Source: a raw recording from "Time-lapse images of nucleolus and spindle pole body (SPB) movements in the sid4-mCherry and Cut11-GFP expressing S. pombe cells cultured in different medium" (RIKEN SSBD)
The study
Live fission yeast (Schizosaccharomyces pombe) grown in five media (YEA with 3% glucose, used here as the reference; YEA with 0.04% glucose; YEA with 3% glucose and NH4Cl; EMM; EMMG) were filmed to study how nutrients affect movements in the nucleus. Each medium was imaged on a single day.

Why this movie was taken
It is one of several fields in EMM minimal medium (standard recipe: ammonium as nitrogen source), not chosen for any event. Green is Cut11-GFP, marking the nuclear envelope. Magenta, taken about 5 s after green, is uncertain: the archive lists Sid4-mCherry (spindle pole body), but the dataset is named "nucleolus" and the body is about 1 µm wide, so it is probably nucleolar. Overlap is white; cell bodies are only faint background. Single panel, 0.16 µm per pixel (about 82 µm across), 60 frames 30 s apart, 0.0 to 29.5 min after acquisition began. Each frame is a maximum projection of 41 planes 0.2 µm apart, lightly smoothed, so depth is lost and envelopes can look like mottled discs. Contrast is fixed; bleaching and drift are uncorrected. Fifteen wholly black frames are missing files. No stimulus is recorded; temperature and time in the medium are unknown.

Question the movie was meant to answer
How, if at all, do the nuclear envelope and the red-marked body move or change shape over 30 min in this medium?

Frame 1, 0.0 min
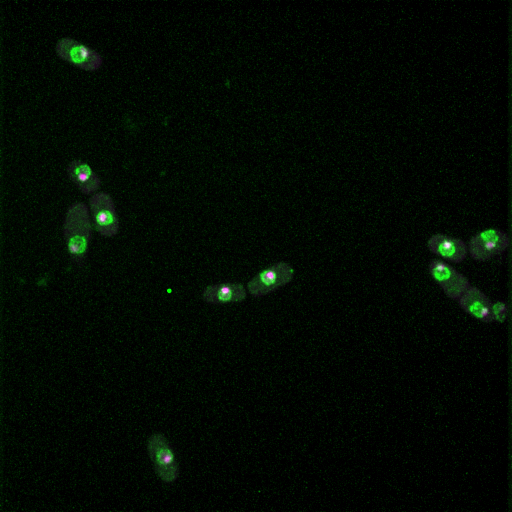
Each fission yeast cell keeps its chromosomes in a nucleus about 3 µm across, enclosed by an envelope studded with pores. Cut11 sits at these pores and, in mitosis, also anchors the spindle poles in the envelope. In interphase, microtubule bundles growing toward the cell ends normally push the nucleus back and forth and keep it near the middle (PMC6829894). Mitosis is closed: the intact envelope elongates, becomes a dumbbell and pinches in two. Over 30 min in EMM, the movie asks how much envelope and red-marked body move or deform without any recorded stimulus.

The cells appear to be in interphase, since the Cut11-GFP nuclei are compact and rounded, with none stretched or dumbbell-shaped. Most carry one body at one side, too broad for a spindle pole body and where a nucleolus would lie. In some cells it extends past the brightest Cut11 signal, as expected if pores are sparser over the nucleolus, which is known in this yeast (PMC8967992), though the 5 s channel delay could add an offset. Two cells joined end to end on the right have a dark boundary and a slight notch between them, so they are probably recently separated sisters. The upper one holds its nucleus near its far end, about 1.3 µm from that tip and over 3 µm from the boundary; the lower nucleus is only slightly off its cell's middle. One cell in the left-hand group has its nucleus close to its lower end. Motion cannot be judged from this single frame.

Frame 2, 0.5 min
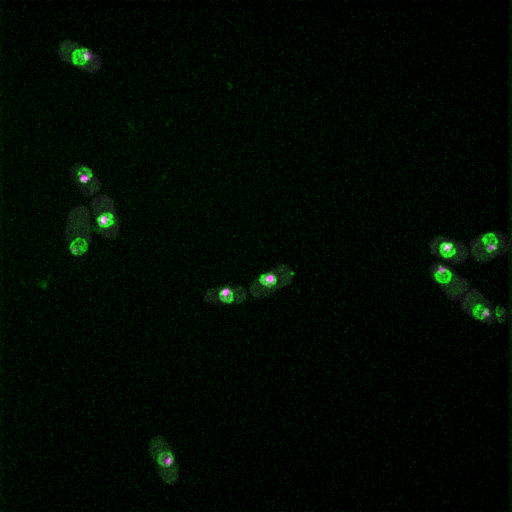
Over these 30 s, the nuclei hold their positions within the cells. Every cell and nucleus shifts by about the same 0.4 µm in the same direction, which is stage or sample drift rather than nuclear transport. With that shared shift discounted, the upper nucleus of the end-to-end pair stays near its cell's far end, the lower one stays close to its cell's middle, and the off-centre nucleus in the left-hand group has not moved toward the cell middle. Any microtubule pushing is therefore balanced, or too weak or slow to show in one interval.

The envelopes stay compact, with no sign of mitotic elongation. The Cut11 mottling differs in detail, perhaps because nuclei rock slightly or pore clusters rearrange, but noise and the projection could do the same. The probable nucleolus keeps its side of each nucleus, shifting by no more than about 0.2 µm relative to the envelope, too little to call movement yet.

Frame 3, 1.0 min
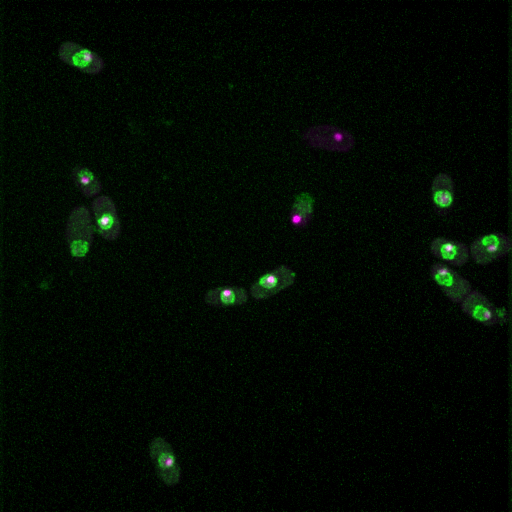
The settled cells keep their nuclei where they were, while three loose cells arrive in the imaged volume. Fission yeast cannot swim, so these cells were probably carried in by fluid or sank onto the surface. One shows its probable nucleolus and cytoplasm but no Cut11 or green cell background, so it most likely arrived after the green stack rather than lacking an envelope. In the second, Cut11 is a diffuse smear with the body displaced beyond it, as expected if the cell moved during imaging, not if its nucleolus left the nucleus. The third has largely come to rest, with the body inside a crisp, rounded envelope near one cell end.

The settled cells share only about 0.2 to 0.3 µm of drift. At a steady rate, that would add roughly 0.05 µm during the channel delay, too little to explain nucleoli extending past the brightest Cut11. Their envelopes remain compact, with no mitotic elongation, and the end-to-end pair has not recentred its nuclei.

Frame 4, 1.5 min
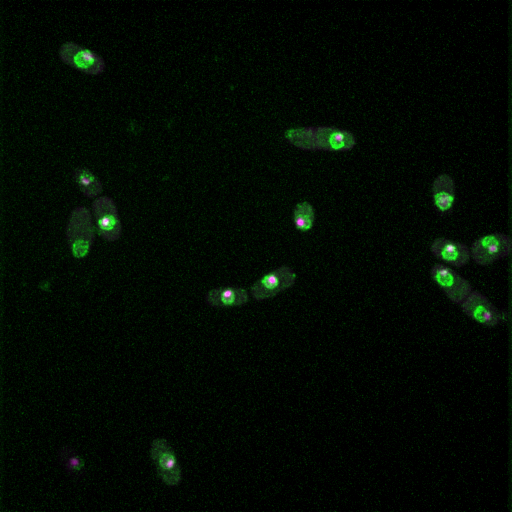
The newly arrived cells now show ordinary interphase nuclei, which supports the earlier reading that cell movement between channels, not nuclear change, separated body from envelope. The cell that showed no Cut11 now has a rounded envelope with the probable nucleolus inside, at one side. The smeared cell has come nearly to rest, and its body now lies within the Cut11 outline. Its short profile suggests that it is tilted or standing partly on end.

Beyond the first cell lies a compartment with no clear nucleus, only a Cut11 patch at its far tip. The two share one straight-sided rod crossed by a dark line, so the compartment is probably a sister still joined at a septum, with its nucleus mostly outside the volume. Another loose cell is only partly captured at lower left.

The settled cells share only about 0.2 µm of drift. Most nuclei stay compact and keep their nucleolus at the same side, and the upper nucleus of the end-to-end pair has not recentred. In the left-hand group, however, the uppermost nucleus has lost over a third of its Cut11 signal since the movie began and the lowest has lost sight of its nucleolus while the cell outlines stay put. That fits nuclei slipping past the edge of the imaged depth, not a change in the nuclei.

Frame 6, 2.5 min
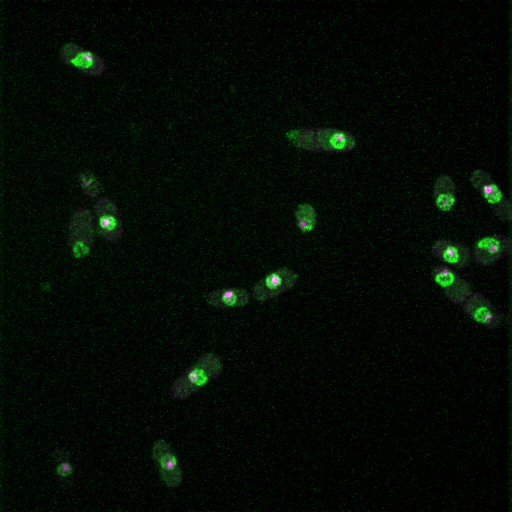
One settled nucleus, in the upper-left cell, appears to change shape. Its Cut11 outline is rounded through 2.0 min, then by 2.5 min tapers to a point away from the probable nucleolus, toward one end of the cell. The cell body shows only the shared drift of about 0.2 µm, so the cell did not visibly move or turn. In other work, microtubules pushing on the envelope deform it, most strongly near the spindle pole body (PMC6829894). That cause is a guess here, since microtubules are unlabelled and the shape appears in one frame. At the right edge, another envelope looks flatter and more crescent-like, though rocking could do this.

The upper nucleus of the end-to-end pair remains near its far end. The newly arrived compartment with a Cut11 patch at its tip persists beside its partner across a dark line, and their shared outline is still straight-sided. They are therefore sisters that have built a septum but not yet come apart. In the left-hand group, the uppermost nucleus halves its Cut11 signal again and its body almost disappears, more evidence that some cells are leaving the imaged depth.

Two more cells have arrived. The lower one first showed its body apart from smeared Cut11, then a normal central nucleus, again indicating movement between channels.

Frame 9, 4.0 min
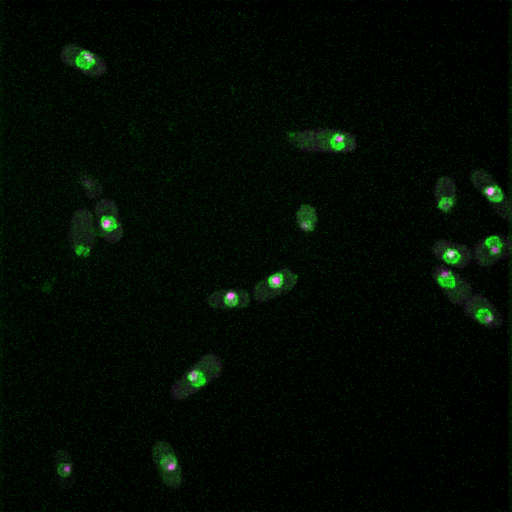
Two envelopes keep changing shape while their cells stay put, so the nuclei are deformable but recover. The point on the upper-left nucleus shortens by 3.0 min and is gone by 3.5 min, leaving a rounded outline at 4.0 min. Such quick recovery fits a brief local pull or push on a springy envelope, probably by microtubules, although tilting could contribute.

The right-edge nucleus changes progressively. Its broad Cut11 crescent narrows by roughly a fifth and lengthens in the other direction, becoming a horseshoe with the probable nucleolus at its opening. The body moves little beyond the shared drift, so the envelope may be reshaping around it, or the nucleus may be rolling in depth. The gap fits sparse pores there, not a broken envelope.

Several incompletely captured cells lose Cut11 together, which suggests axial drift out of the volume rather than shrinking nuclei. The upper nucleus of the end-to-end pair remains near its far end, and no nucleus shows mitotic elongation.

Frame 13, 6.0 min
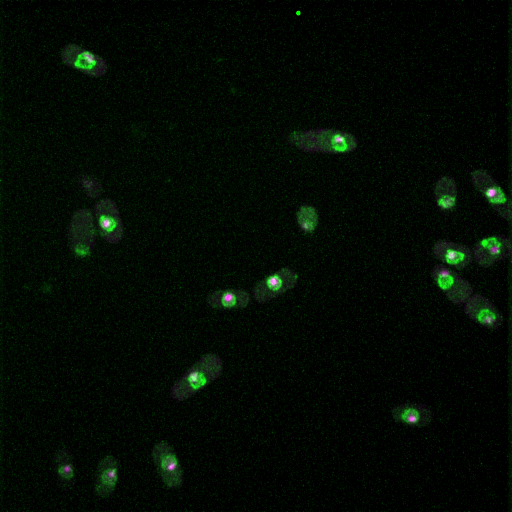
The nuclear envelopes keep deforming locally while the nuclei stay in place, so shape varies more than position in these cells. In the right-edge nucleus, the horseshoe broadens again: Cut11 reaches out on one flank by 5.5 min and forms a bright, roughly 1 µm lobe by 6.0 min, while the probable nucleolus stays at the opening. The lobe could be envelope drawn out by a force, or a fold or roll that stacks membrane in projection. Cut11 also gathers at spindle poles in mitosis, but this lobe looks too broad for one pole and there is no elongation.

The upper-left nucleus is rounded at 5.0 min and angular by 6.0 min, and the nucleus in the cell just above the end-to-end pair is drawn out at one corner from 5.0 min. Brief microtubule pushing is a plausible but untested cause. The upper nucleus of the pair stays near its far end.

Two newly settled cells, near the bottom, have rounded nuclei with the body at one side. The joined sister's Cut11 patch fades, consistent with it leaving the volume; its rod is still straight-sided at the septum.

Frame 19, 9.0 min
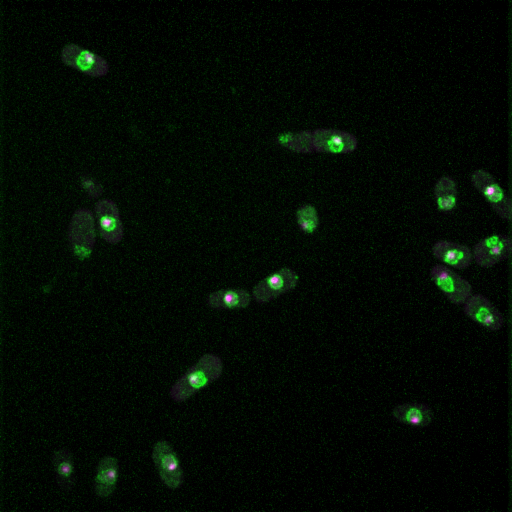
The joined sisters at the upper right come apart between 8.0 and 9.0 min, the clearest cell-cycle event so far. Through 8.0 min they form one straight-sided rod crossed by a dark septum. At 9.0 min a notch appears at the septum, the boundary has moved about 0.6 µm, and the two ends begin to bulge and round. In other work, glucanases erode the wall around the septum, then turgor helps finish splitting it (PMC8471060); the step seen within one minute fits that last release. The far end of the nucleated cell stays fixed while its new end advances, and its nucleus moves about 0.4 µm toward the new end, keeping near the middle of the longer cell. The sister is pushed outward and more of its Cut11 comes into view, so its brightening is partly this movement.

The upper nucleus of the end-to-end pair also deforms. Its envelope stays round through 8.0 min, then at 9.0 min tapers toward its cell's middle, while the probable nucleolus remains at the far end. A brief microtubule pull or push is plausible; one frame cannot exclude tilting, and the asymmetric point does not establish mitosis.

The nucleus just above the pair loses its corner, then extends a lobe on the same side at 9.0 min, suggesting repeated force at one site. The right-edge nucleus absorbs its lobe into a compact ring by 7.5 to 8.0 min, then becomes narrower and pinched.

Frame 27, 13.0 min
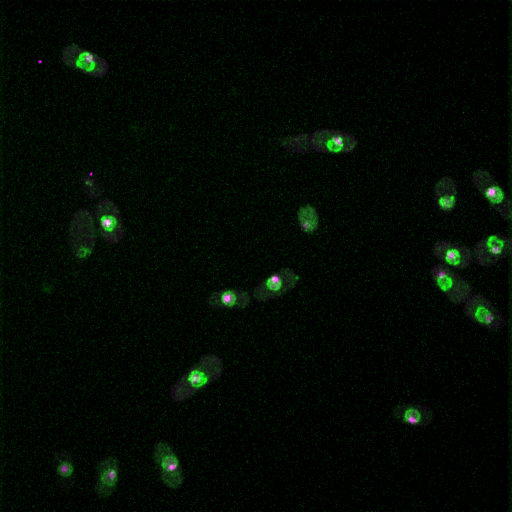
The separated sisters continue to round their new ends. The waist between them narrows from about 3.8 µm at 9.0 min to about 3.2 µm at 13.0 min, and the nucleated cell is now about 1 µm longer than when it was flush against the septum. Its nucleus holds the middle of that longer cell, so centring keeps pace with the new end. The sister's Cut11 fades again; it now lies at a slight angle to its partner, so tilting as well as axial drift may have taken its nucleus out of the volume.

The deformed nuclei elsewhere mostly spring back without being carried through their cells, so the forces acting on them seem brief and the envelope elastic. In the upper cell of the end-to-end pair, the taper is largely gone by 9.5 min. The nucleus stays compact near its far end with its probable nucleolus still at that end, which argues against early mitotic elongation. Just above the pair, the lobe sharpens to a point at 9.5 min, then is withdrawn into a nearly round outline by 11.5 min and stays so through 13.0 min. A microtubule pushing and then shrinking away would fit, though microtubules are unlabelled.

The right-edge envelope reopens from its pinched form into a horseshoe around the body, while the upper-left nucleus becomes angular again by 12.5 to 13.0 min. In the left one of the two central cells, the nucleolus passes from the upper side to near the nuclear centre by 12.0 min, so this nucleus is probably rolling.

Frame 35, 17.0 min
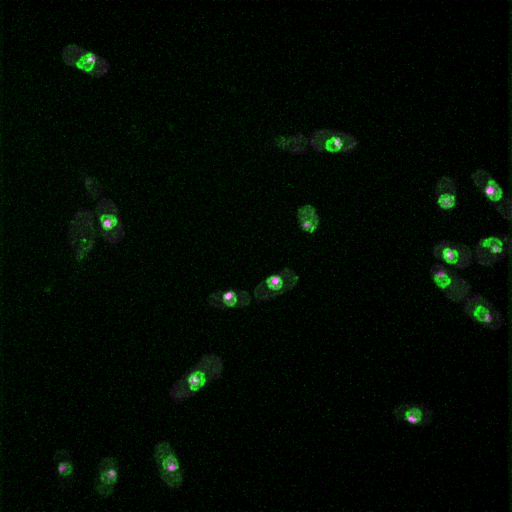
A nucleus in the left-hand group begins to leave its cell's lower end. Its partly captured Cut11 patch sits there through 16.0 min; at 17.0 min the signal is spread from the old position to about 2 µm nearer the cell middle, while the cell outline stays put. Microtubule-driven recentring is plausible, but from one diffuse frame rolling or tilting of this incompletely captured nucleus remains possible.

Its neighbour's nucleus changes orientation at the same time. From 15.5 min the Cut11 outline sits slightly higher over a nearly stationary nucleolus, which comes to lie on the lower side rather than the left. In the left central cell, the nucleolus has moved out to the left side by 14.0 min. Such shifts suggest that some nuclei rotate, although a nucleolus moving inside its nucleus would look alike.

The right-edge nucleus returns to a form it held earlier. The horseshoe is still compact at 13.5 min, opens by 14.5 min and spreads into a broad Cut11 crescent by 15.5 min that persists at 17.0 min, with the probable nucleolus still on its open side. A shape lasting over a minute fits a single brief push less well, so quick elastic recovery does not cover every nucleus. The upper-left nucleus again rounds up by 15.5 min and is angular at 17.0 min.

The separated sisters keep rounding, with a waist near 3 µm, and Cut11 returns at the smaller sister's tip. The upper nucleus of the end-to-end pair remains near its far end.

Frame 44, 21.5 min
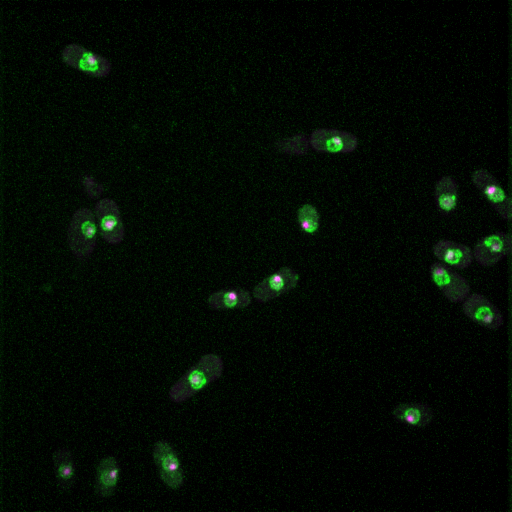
The left-hand nucleus travels through its cell to and just past the middle, unlike the mostly stationary nuclei around it. By 17.5 to 18.5 min its Cut11 has gathered into a patch about 1.4 µm from where it rested, and by 21.5 min it is a complete, rounded envelope containing the probable nucleolus, some 3.5 µm from the start. That averages about 0.6 µm per minute, while the cell outline barely shifts. As it rises, the separated sister's Cut11 fades, so a shared axial drift cannot explain it; the cell probably slopes, and the nucleus enters the volume as it climbs. In other work, actin-cable-dependent nuclear movement runs at only about 0.012 µm per minute (PMC8015250), so microtubule pushing is the better guess, though unlabelled.

The nucleolus in the left central cell swings from the left through the upper side to the upper right by 19.5 to 21.5 min while the nucleus stays near the cell middle, consistent with rotation in place.

The right-edge crescent persists through 18.5 min, then closes partly around its body by 21.5 min. The end-to-end pair's upper nucleus stays near its far end, showing that nuclear repositioning is not shared across cells. The separated sisters' waist has narrowed to below 3 µm.

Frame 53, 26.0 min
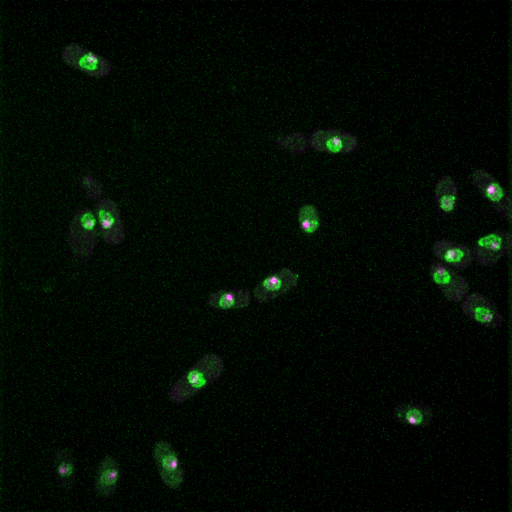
The left-hand nucleus does not settle at its cell's middle. It moves about 1.2 µm farther toward the upper end over 4.5 min, in small steps of similar direction and at under half its earlier speed, while the cell barely shifts. Its envelope stays complete and rounded with the probable nucleolus inside, so this is transport of the whole nucleus and not simple centring. In other work microtubules push nuclei in short bursts, and an imbalance in their pushing could sum to this slow drift. In the two central cells, nuclei also shift within their outlines by about 0.5 µm between 25.0 and 26.0 min, their bodies by slightly less.

Elsewhere shape changes dominate. The nucleus beside the travelling one stays rounded through 25.0 min, then tapers toward its cell's upper end at 26.0 min. The right-edge envelope spreads again into a broad lobe from 24.5 min, repeating an earlier form. In the long lower cell, the nucleus has a corner at 23.0 min that is gone by 24.5 min; the detached spot at 22.0 min lasts one frame and is not evidence of envelope shedding. The upper nucleus of the end-to-end pair remains near its far end, while the lower one stays within about half a micrometre of its cell's middle.

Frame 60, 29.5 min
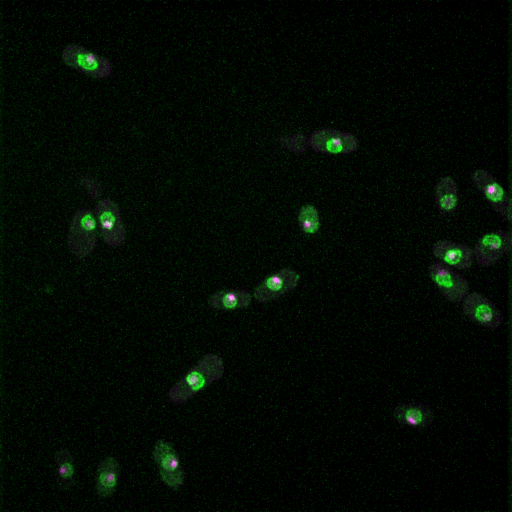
The upper nucleus of the end-to-end pair stretches again toward its cell's middle, now for longer than at 9.0 min. It is compact through 27.0 min, then by 28.0 min the Cut11 envelope lengthens along the cell axis and stays so through 29.5 min, with the probable nucleolus still near the far end. Sustained microtubule force could do this, though tilting remains possible. Mitosis is unlikely in such a short, probably newly separated cell, but the movie ends before recovery can be checked.

The upper-left nucleus also ends deformed: rounded at 27.5 min, it flattens from 28.5 min into an ellipse about 1.5 times longer than wide, roughly along its cell. The left-hand neighbour of the travelling nucleus rounds up by 27.5 to 28.0 min, then bulges toward the same upper end again at 29.0 to 29.5 min, so force seems to return to one site. Only the right-edge lobe relaxes for good, into a compact form by 27.5 to 28.0 min. The travelling nucleus has stopped near its cell's upper end, so that transport was a limited episode.

Over 30 min, then, envelopes deform repeatedly while most nuclei stay within about a micrometre of where they started. Many nucleoli keep their sides, a few shift around the nucleus, one pair of sisters separates, and no nucleus divides. Microtubule forcing remains the leading guess; unlabelled microtubules and lost depth leave it untested.

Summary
Each fission yeast nucleus is an elastic envelope studded with Cut11-bearing pores, with the probable nucleolus at one side. In other work, microtubules growing toward the cell ends push on this envelope, deform it and keep the nucleus near the middle (PMC6829894). Here most nuclei stay within about 1 µm of their starting place while their outlines change. The upper-left nucleus grows a point at 2.5 min, rounds up by 3.5 min, turns angular again at 6.0, 13.0 and 17.0 min, and ends flattened. The right-edge envelope alternates between horseshoe and crescent, sometimes for minutes. The upper end-to-end nucleus stretches at 9.0 min and again from 28.0 to 29.5 min.

One left-hand nucleus rests near its cell's lower end until 16.0 min, then crosses almost 5 µm to near the upper end by 26.0 min, moving at about 0.6 µm per minute up to 21.5 min.

At the upper right, two sisters joined at a septum come apart between 8.0 and 9.0 min. The nucleated sister's new end advances about 1 µm and its nucleus keeps to the middle of the longer cell. No nucleus divides in this field, whereas in another EMM field nuclei do form dumbbells and separate, so division is possible in this medium.

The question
The movie answers it partly. In EMM, envelopes deform repeatedly, usually over one to a few minutes and often reversibly (2.5 to 3.5, 9.0 to 11.5 and 14.5 to 28.0 min), while large translocation is rare: one clear case. The probable nucleolus shows no clear shape change. In many cells it keeps its side of the nucleus, but in the left central cell it moves from the upper side to the left and then to the upper right (8.0 to 23.0 min), and in the travelling nucleus's neighbour it goes from the left to the lower side (15.5 to 18.5 min), so some nuclei probably rotate.

Projection mixes deformation with rolling, and axial drift alters incompletely captured nuclei. The forces are unlabelled, and one field cannot show whether EMM changes any of this.

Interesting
1. The left-hand nucleus crosses most of its cell length (16.0 to 26.0 min). I am confident it moved, since it ends as a complete envelope with its nucleolus while other shallow cells fade. This could be unbalanced microtubule pushing or loss of anchorage; the known actin-cable-dependent movement is far slower (PMC8015250). Keeping the full stacks, labelling tubulin and adding a microtubule inhibitor such as MBC would test it.

2. The right-edge envelope returns to similar shapes, with its Cut11-poor opening at the nucleolus, where pores are known to be sparser (PMC8967992). That region may be mechanically distinct, or the nucleus may simply roll. I am confident of the recurring outline but not of the cause. A membrane marker independent of pores, followed in three dimensions, would separate the two.

3. Nuclei of young cells are centred differently. In the separating upper-right cell the nucleus follows the middle as the new end bulges (8.0 to 17.0 min). In the end-to-end pair the lower nucleus wanders within about half a micrometre of its middle throughout, while the upper stays near its far end and stretches. Confidence in the positions is good, but that the pair are sisters is inferred, since their birth was not seen. Filming sister pairs from division with labelled microtubules would test why one recentres and the other does not.

